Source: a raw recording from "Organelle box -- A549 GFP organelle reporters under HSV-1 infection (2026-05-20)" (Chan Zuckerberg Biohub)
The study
Live A549 human lung adenocarcinoma cells, each well carrying one GFP-tagged organelle marker, were left uninfected or given mCherry-tagged herpes simplex virus 1 (HSV-1) at MOI 3 and imaged on a spinning-disk confocal.

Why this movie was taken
It is one of 16 fields from infected well C3, part of a systematic collection comparing organelles with and without virus; this marker's uninfected control is well D3 (9 fields). Nobody selected the field for an event. Four panels show the same field: top left, GFP-COG8 (Golgi marker), maximum projection that may not span the cells' whole depth; top right, label-free phase, one plane; bottom left, viral mCherry, which fills infected cells, one plane; bottom right, Hoechst (DNA), one plane. Eight frames, at 0, 3, 6, 9, 12, 15, 18 and 21 h after virus was added; 0.349 µm per pixel. Cells can move, divide or detach unseen between frames. Fluorescence has fixed contrast and gamma 0.7, and the brightest parts can saturate; bleaching, drift and focus are not corrected. Fields of one well may overlap and are not independent replicates.

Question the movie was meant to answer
Do the COG8-labelled Golgi, cell shape, nuclei and viral mCherry signal change over 21 h after HSV-1 is added, and if so, when and in which cells?

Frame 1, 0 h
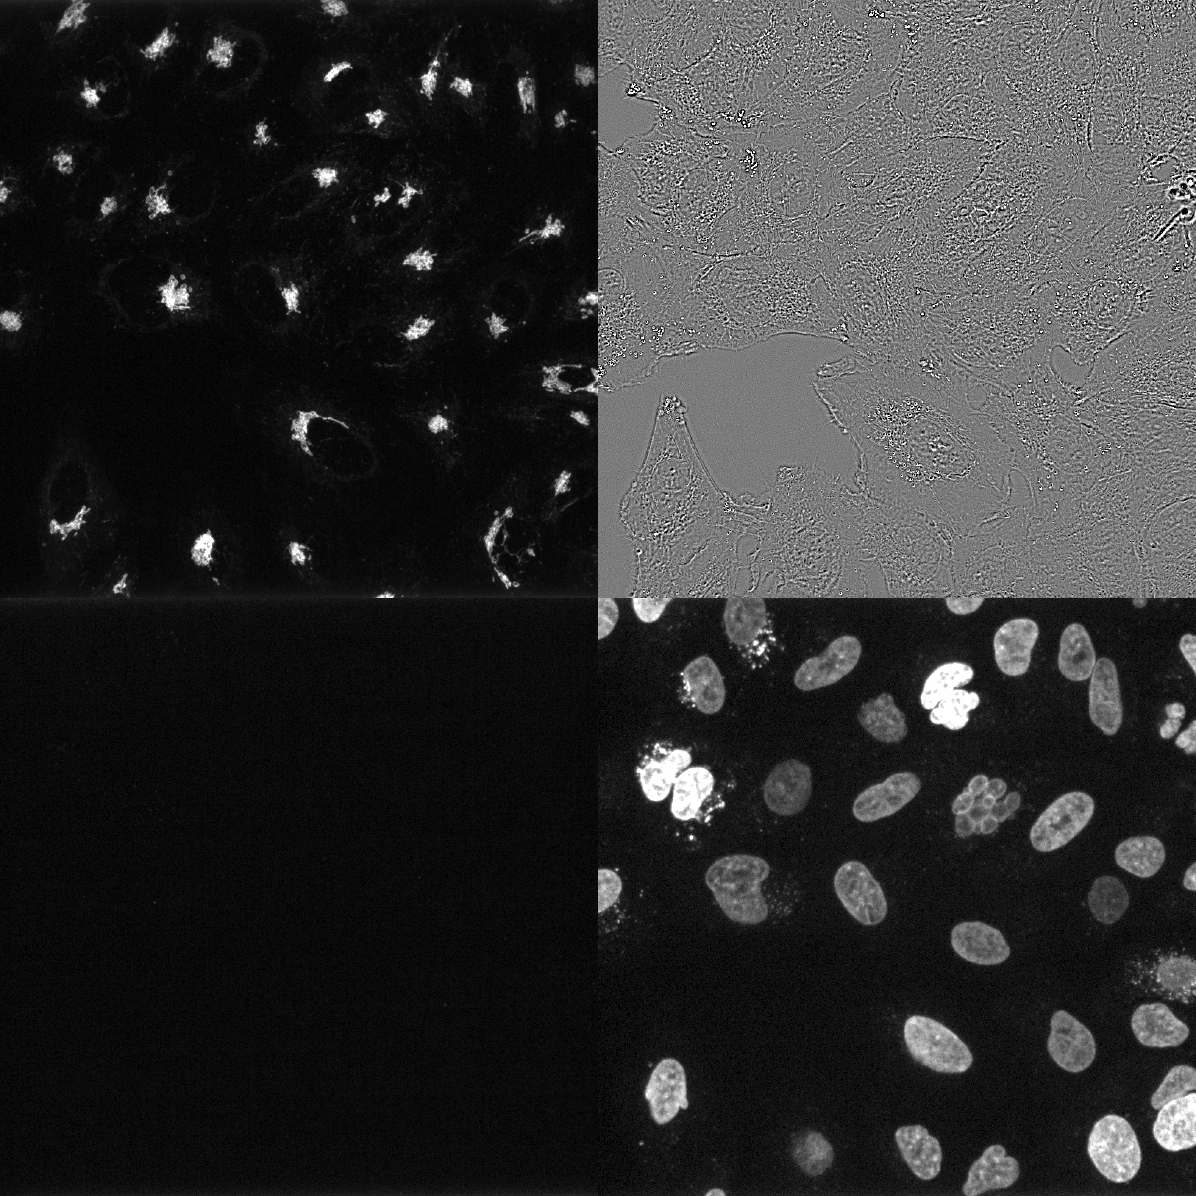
These A549 lung carcinoma cells are still in their pre-expression state, giving a baseline for judging infection. GFP-COG8 marks a subunit of the COG complex, which tethers vesicles recycling between Golgi cisternae and so keeps glycosylation enzymes in place. In most cells the Golgi is a compact cluster beside the nucleus, as expected when microtubule motors gather its stacks near the centrosome. A few cells, including a large one bordering the gap, instead have it stretched into ribbons or a loose net along the nucleus, so an extended Golgi alone will not prove infection.

HSV-1 delivers its genome to the nucleus, replicates there, and relies on the secretory pathway to process its glycoproteins and envelop new particles. In other work, infection disperses the Golgi late; this movie asks whether that happens here and in which cells.

No cell shows viral mCherry above background, consistent with no detectable viral expression yet, though virions could already be bound. The cells are flat and spread in a nearly continuous sheet. Most nuclei are smooth ovals, but several are lobed, and one cell holds a cluster of small nuclei, probably from earlier faulty mitosis. Hoechst-positive cytoplasmic specks beside some nuclei also predate any viral effect.

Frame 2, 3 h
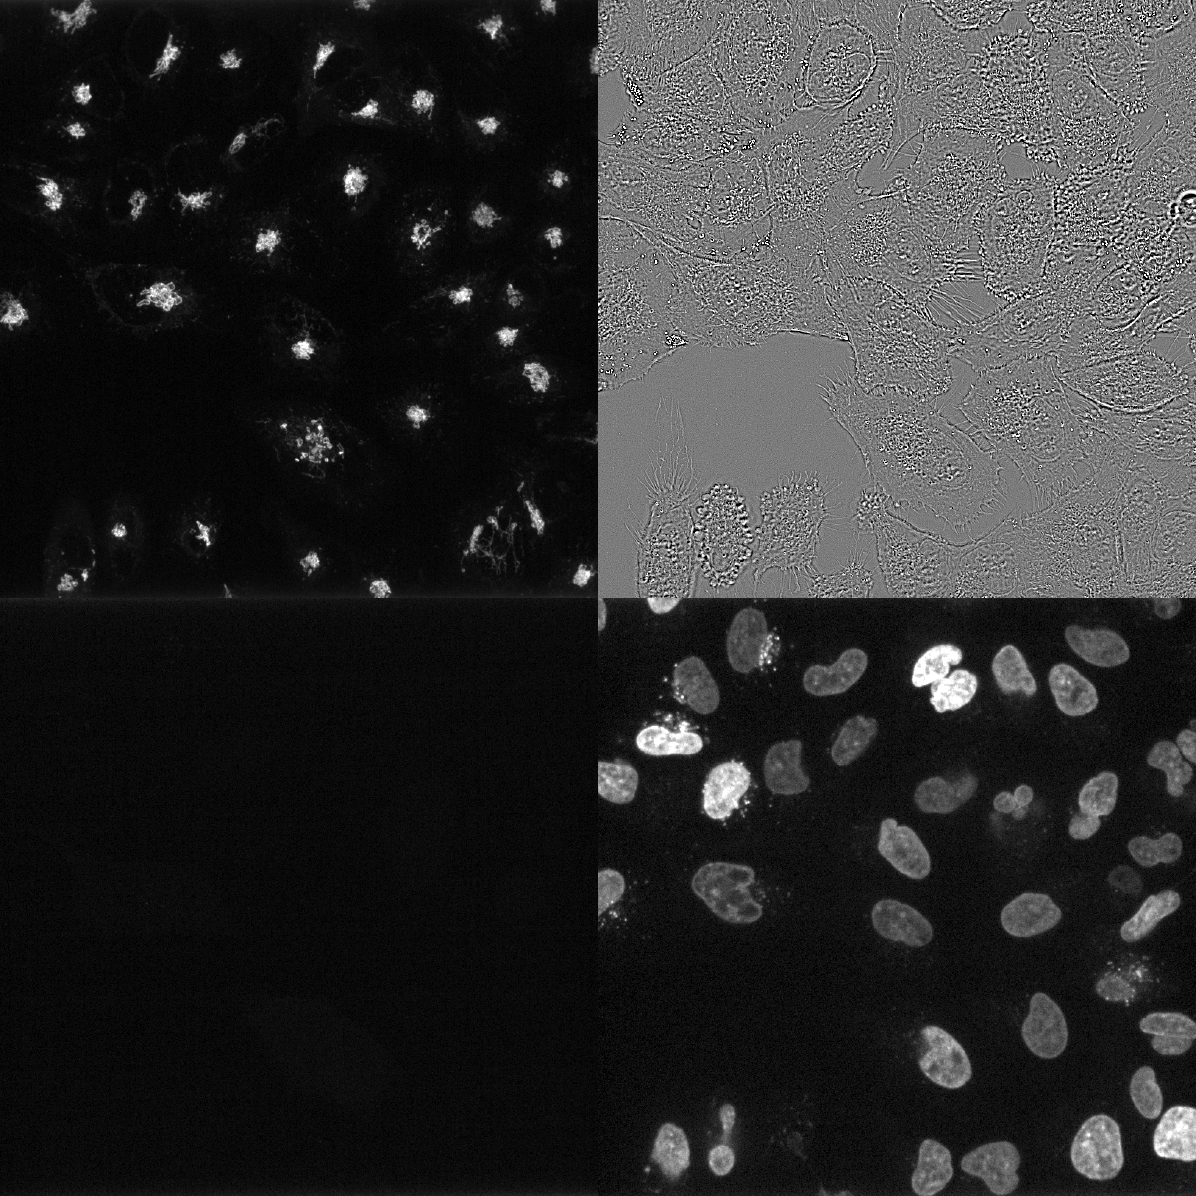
The sheet is contracting, and several cells now show the first traces of viral expression. mCherry is just above background across at least four cells: most clearly the large cell bordering the gap, and more faintly the cell with the large lobed nucleus at the gap's upper edge, the cell holding the cluster of small nuclei, and another near it.

The Golgi has clearly broken up only in the gap cell, where the COG8-labelled ribbon is now scattered puncta and short threads over the nucleus. Its nucleus, a smooth oval at 0 h, is notched and has Hoechst-poor patches. The lobed nucleus has similar patches, but its Golgi remains clustered. The patches could be nascent viral replication compartments, though nuclear folding could look similar in one plane. Trace expression can therefore precede visible Golgi breakup.

Most other Golgi are still compact, so dispersal is not general. Cell retraction is more widespread: edges have pulled back, leaving thin retraction fibres and new spaces between neighbours, and more nuclei look dented. In uninfected well D3, cells instead spread into their gaps over these 3 h, so ordinary culture is unlikely to explain it. Contractility or weakened adhesion, begun before the reporter is detectable, is a better guess.

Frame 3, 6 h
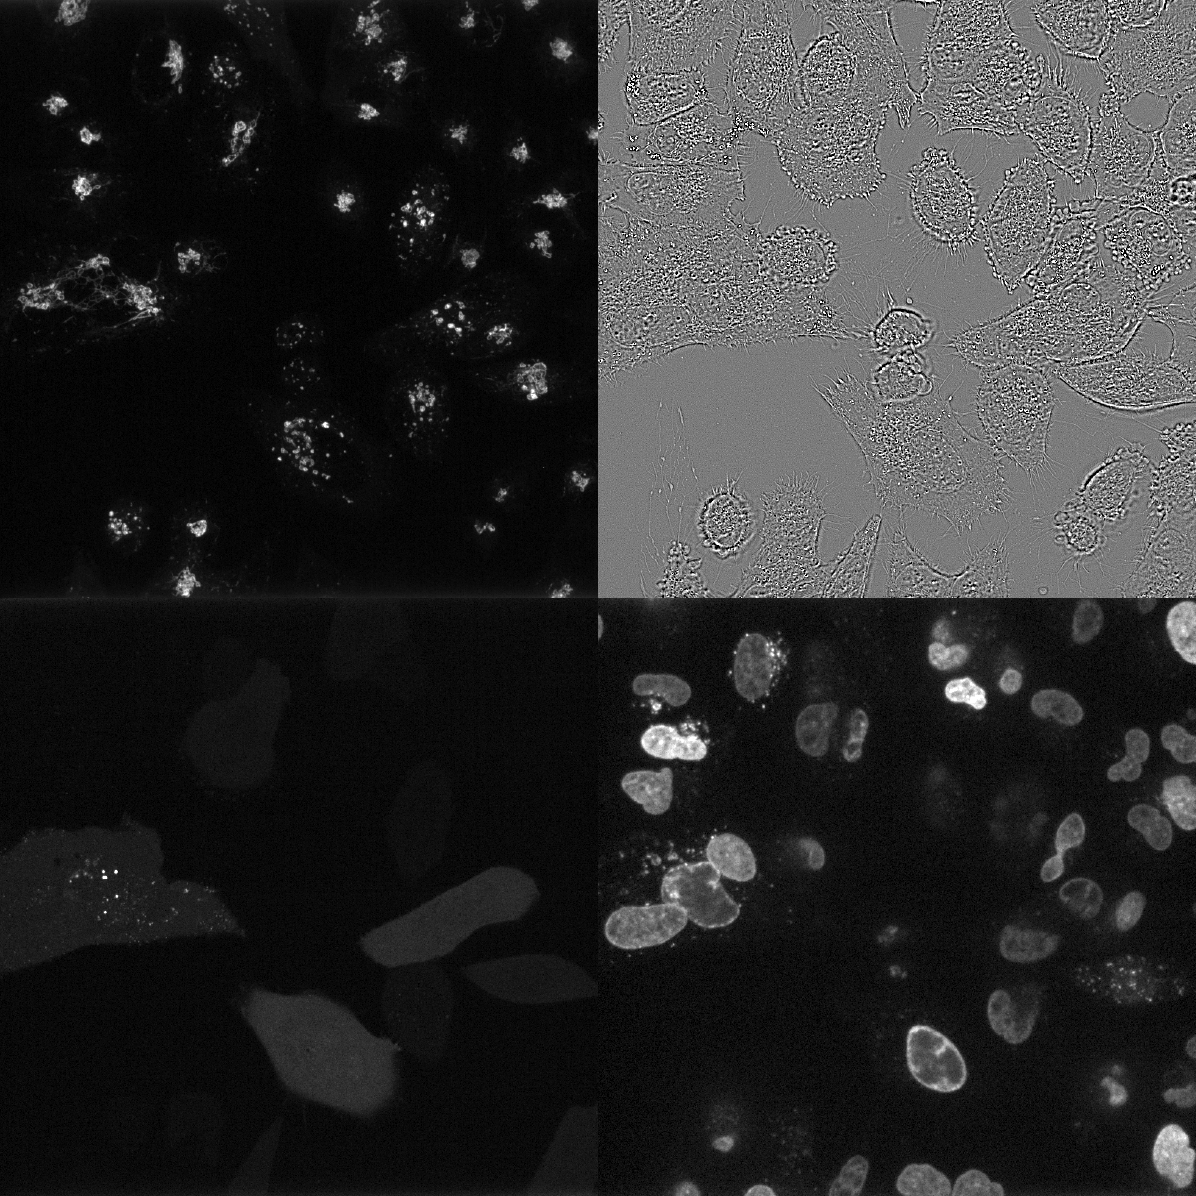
Viral expression is now clear in several cells, though unevenly. The gap-bordering cell suspected at 3 h is filled with mCherry, and its chromatin is pushed into a rim with one strand crossing a Hoechst-poor interior. This favours expanding viral replication compartments over nuclear folding. The lobed nucleus at the gap's upper edge shows the same rim, supporting the earlier suspicion.

Golgi breakup largely tracks infection: COG8 forms separate round blobs in the gap cell, the elongated mCherry-positive cell and two dimmer ones, but remains clustered or ribbon-like in other dim cells. Dispersal probably follows a cell's viral progress. The small round pair above the gap cell has fine COG8 puncta without detectable mCherry, and stands where one cell with a single compact Golgi lay at 3 h, so division probably explains it.

The lobed nucleus and two others now abut within one evenly mCherry-filled outline, and a Golgi net bridges two clusters. At 3 h the trace mCherry around the lobed nucleus enclosed one nucleus and one Golgi and stopped short of its neighbours. Virus-driven fusion fits this well, although wild-type HSV-1 rarely fuses cells (PMC5962101); overlap is less likely given the even signal. Gaps have widened, and cells without detectable mCherry retract too.

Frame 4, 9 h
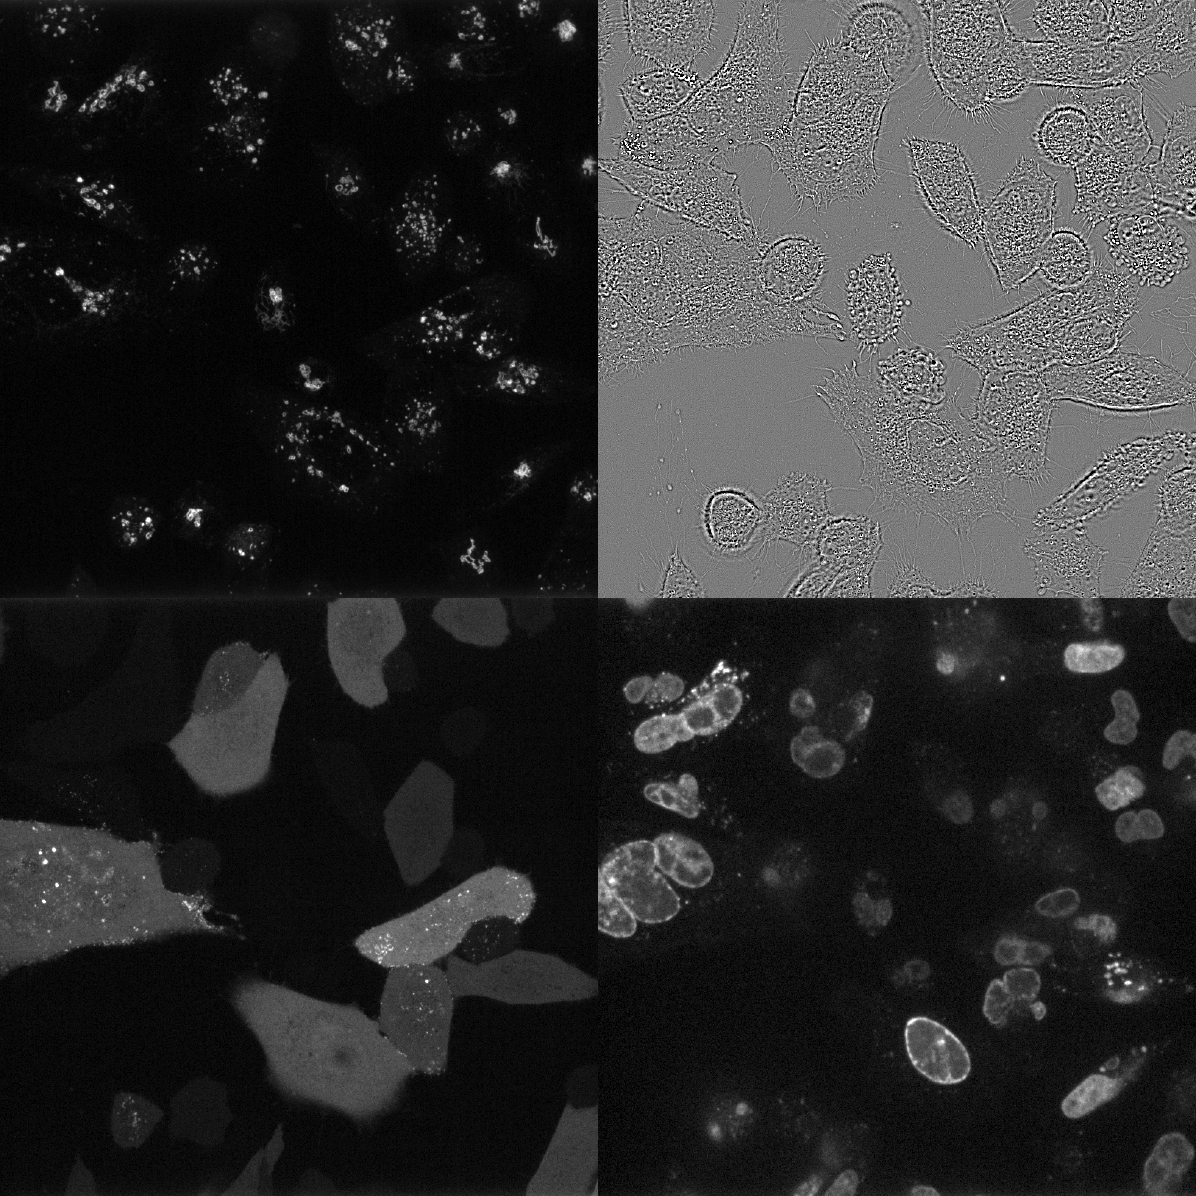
Infection has spread through much of the visible population. Diffuse mCherry has strengthened in the cells already positive and appeared in several others, probably because cells infected early reach strong viral expression at different times. Round Hoechst-poor chambers now divide several upper-left nuclei, and all three abutting nuclei have them, as expected if viral replication compartments displace chromatin. That fits a shared cytoplasm, but independent infection would look the same.

The Golgi is fragmenting in step: COG8 blobs multiply in mCherry-positive cells, the ribbons bridging the abutting nuclei have largely gone, and the gap cell's puncta now ring its nucleus. Compact Golgi persist mainly in cells with little mCherry. The small pair has separated and its COG8 has regathered, strengthening division as the cause of its earlier dispersal.

mCherry puncta appear in the elongated cell and its neighbours, including one barely filled with mCherry. They could be viral assemblies or endocytosed material. Sharp boundaries in mCherry between these cells argue against fusion there.

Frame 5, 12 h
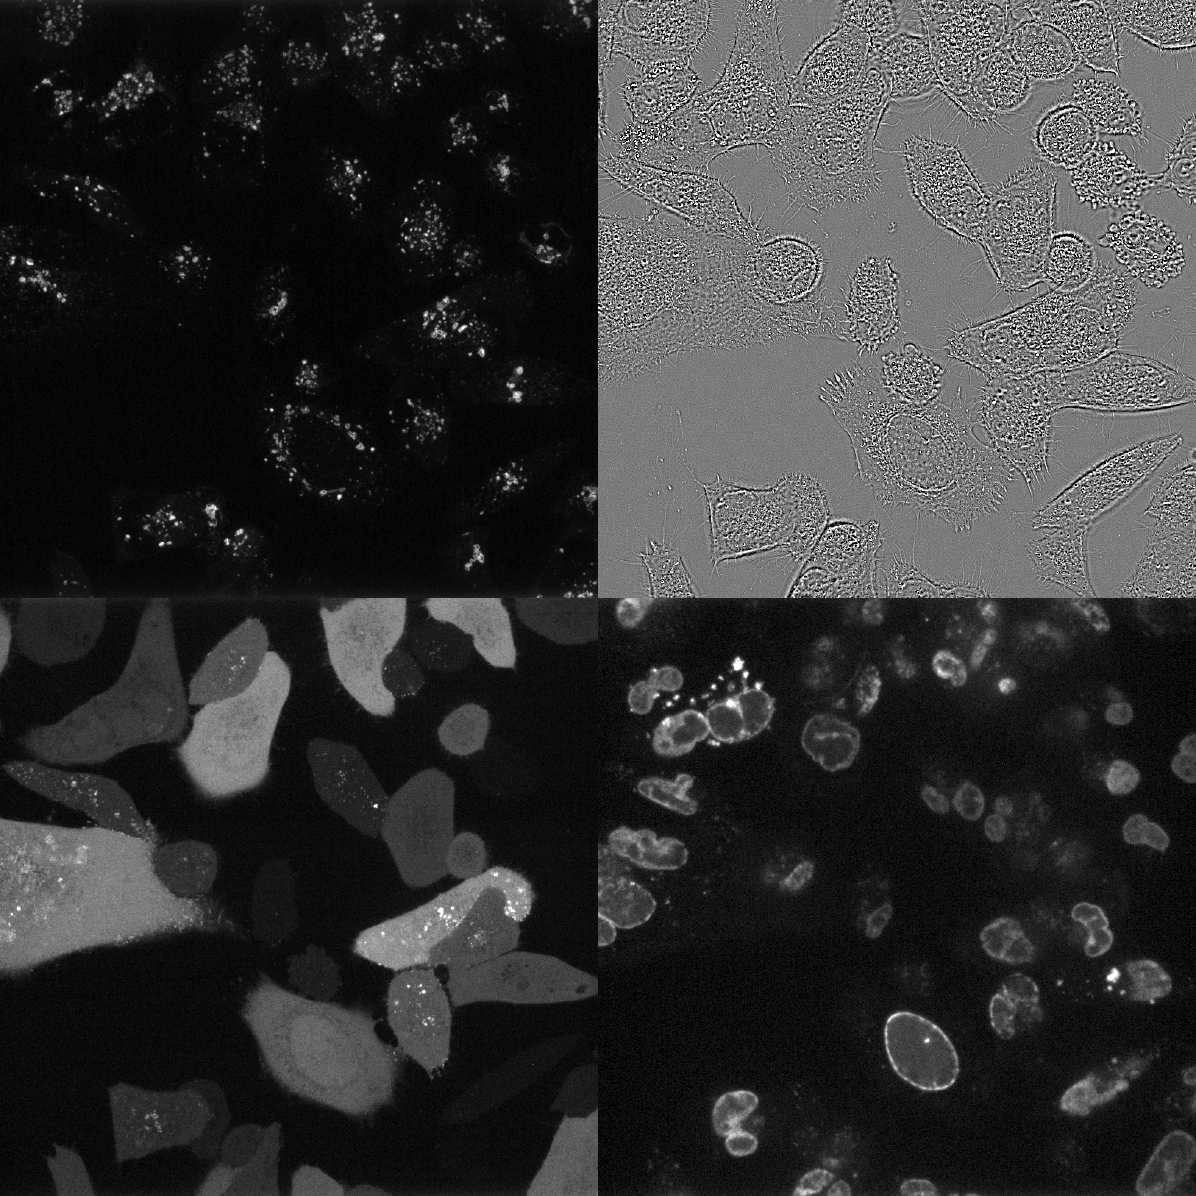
By 12 h most cells in view are expressing viral mCherry, though about six of roughly forty remain at or barely above background. Cells barely positive at 9 h have filled in, including the spindle cell above the large multinucleate cell and the round cell beside it. This could reflect slow first infections or progeny from early cells; timing alone cannot decide. In the triangular upper-left cell, the nuclei already held Hoechst-poor chambers at 9 h, when mCherry was very faint, so nuclear remodelling can precede strong reporter signal.

The gap cell has lost its chromatin strand, leaving a thin rim and one bright spot around a nearly empty nucleus. That nucleus has grown by more than a third in cross-section since 9 h, from about 410 to 570 µm², and its mCherry now exceeds the cytoplasm's by about a fifth. A viral compartment probably occupies most of it; in Vero cells nuclei also enlarge by 12 h as chromatin is pushed outward (PMC6832731).

COG8 is now mostly fine puncta, and few compact Golgi remain. The small separated pair, regathered at 9 h, is scattering again as faint mCherry appears, this time probably from infection.

mCherry puncta have enlarged and cluster deep in several cells, while sharp mCherry boundaries persist around the elongated cell, still arguing against fusion there. A rounded lower-left cell has re-spread despite expressing mCherry, so rounding is reversible.

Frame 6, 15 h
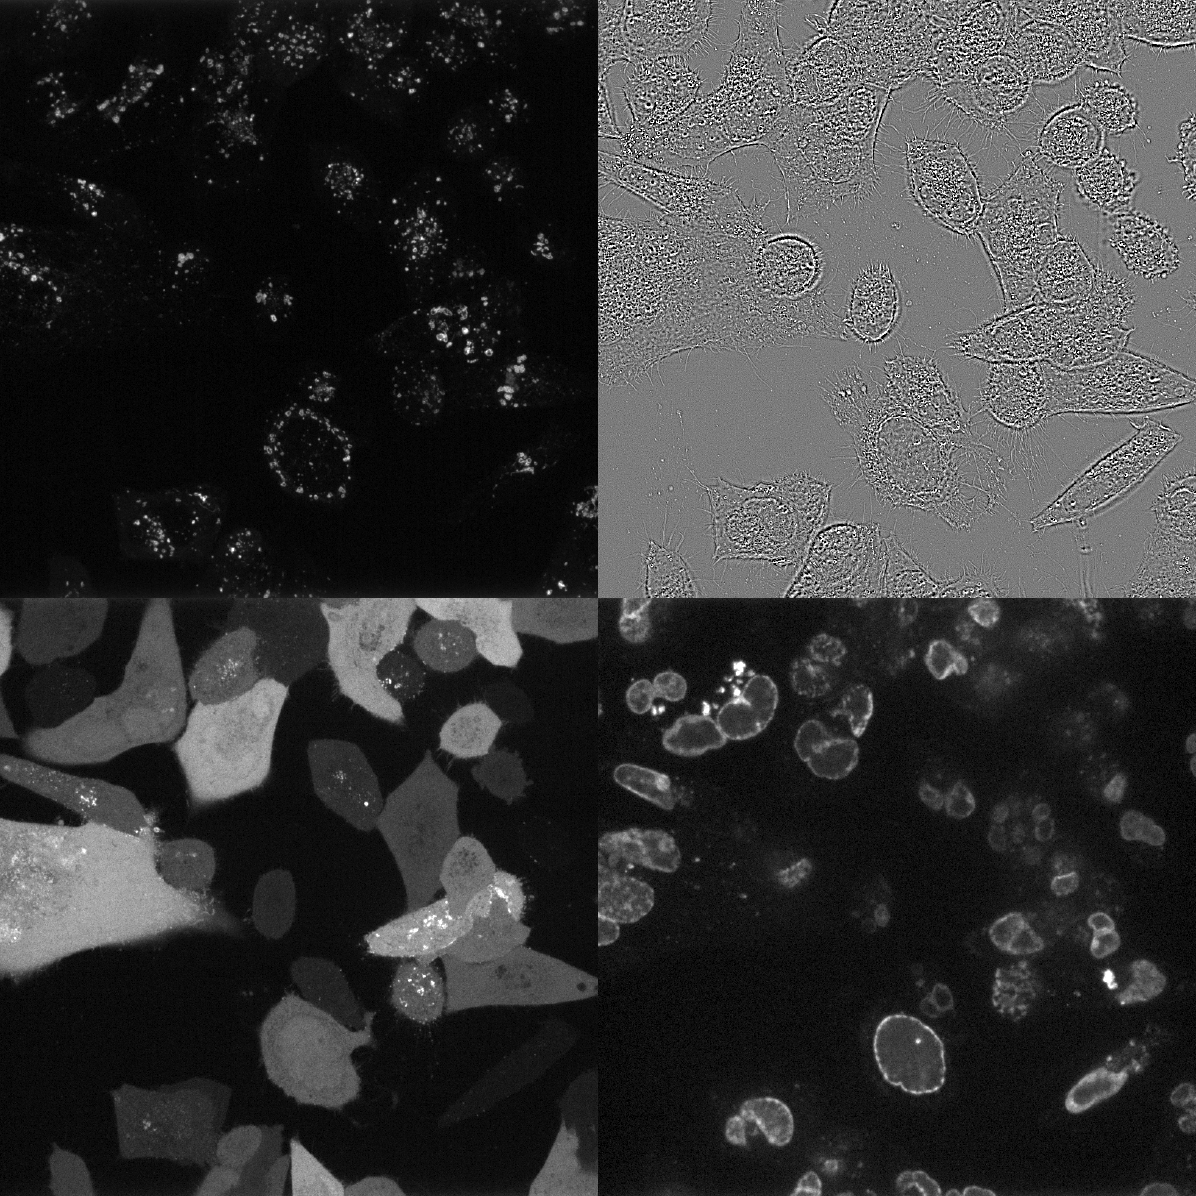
Infection is now consolidating within cells. The triangular cell's abutting nuclei have lost most of their internal chromatin partitions and show smooth rims around larger Hoechst-poor interiors, as expected if replication compartments coalesce. In the puncta-rich cell below the elongated one, chromatin instead forms a coarse mesh as the cell rounds; many small compartments or early condensation could explain this.

The gap cell's body has drawn in, leaving retraction fibres, and its COG8 puncta form a tighter ring around the nucleus. The Golgi fragments are probably carried inward with the shrinking cytoplasm. One member of the small pair has rounded, while the other has spread against the gap cell, so shape does not simply follow infection.

In the spindle cell, mCherry puncta and COG8 fragments, both strung out at 12 h, now cluster in about the same place. Shared transport toward the cell centre could gather them; secretory, endosomal and signal bleed-through explanations remain open. Sharp mCherry boundaries still argue against widespread fusion.

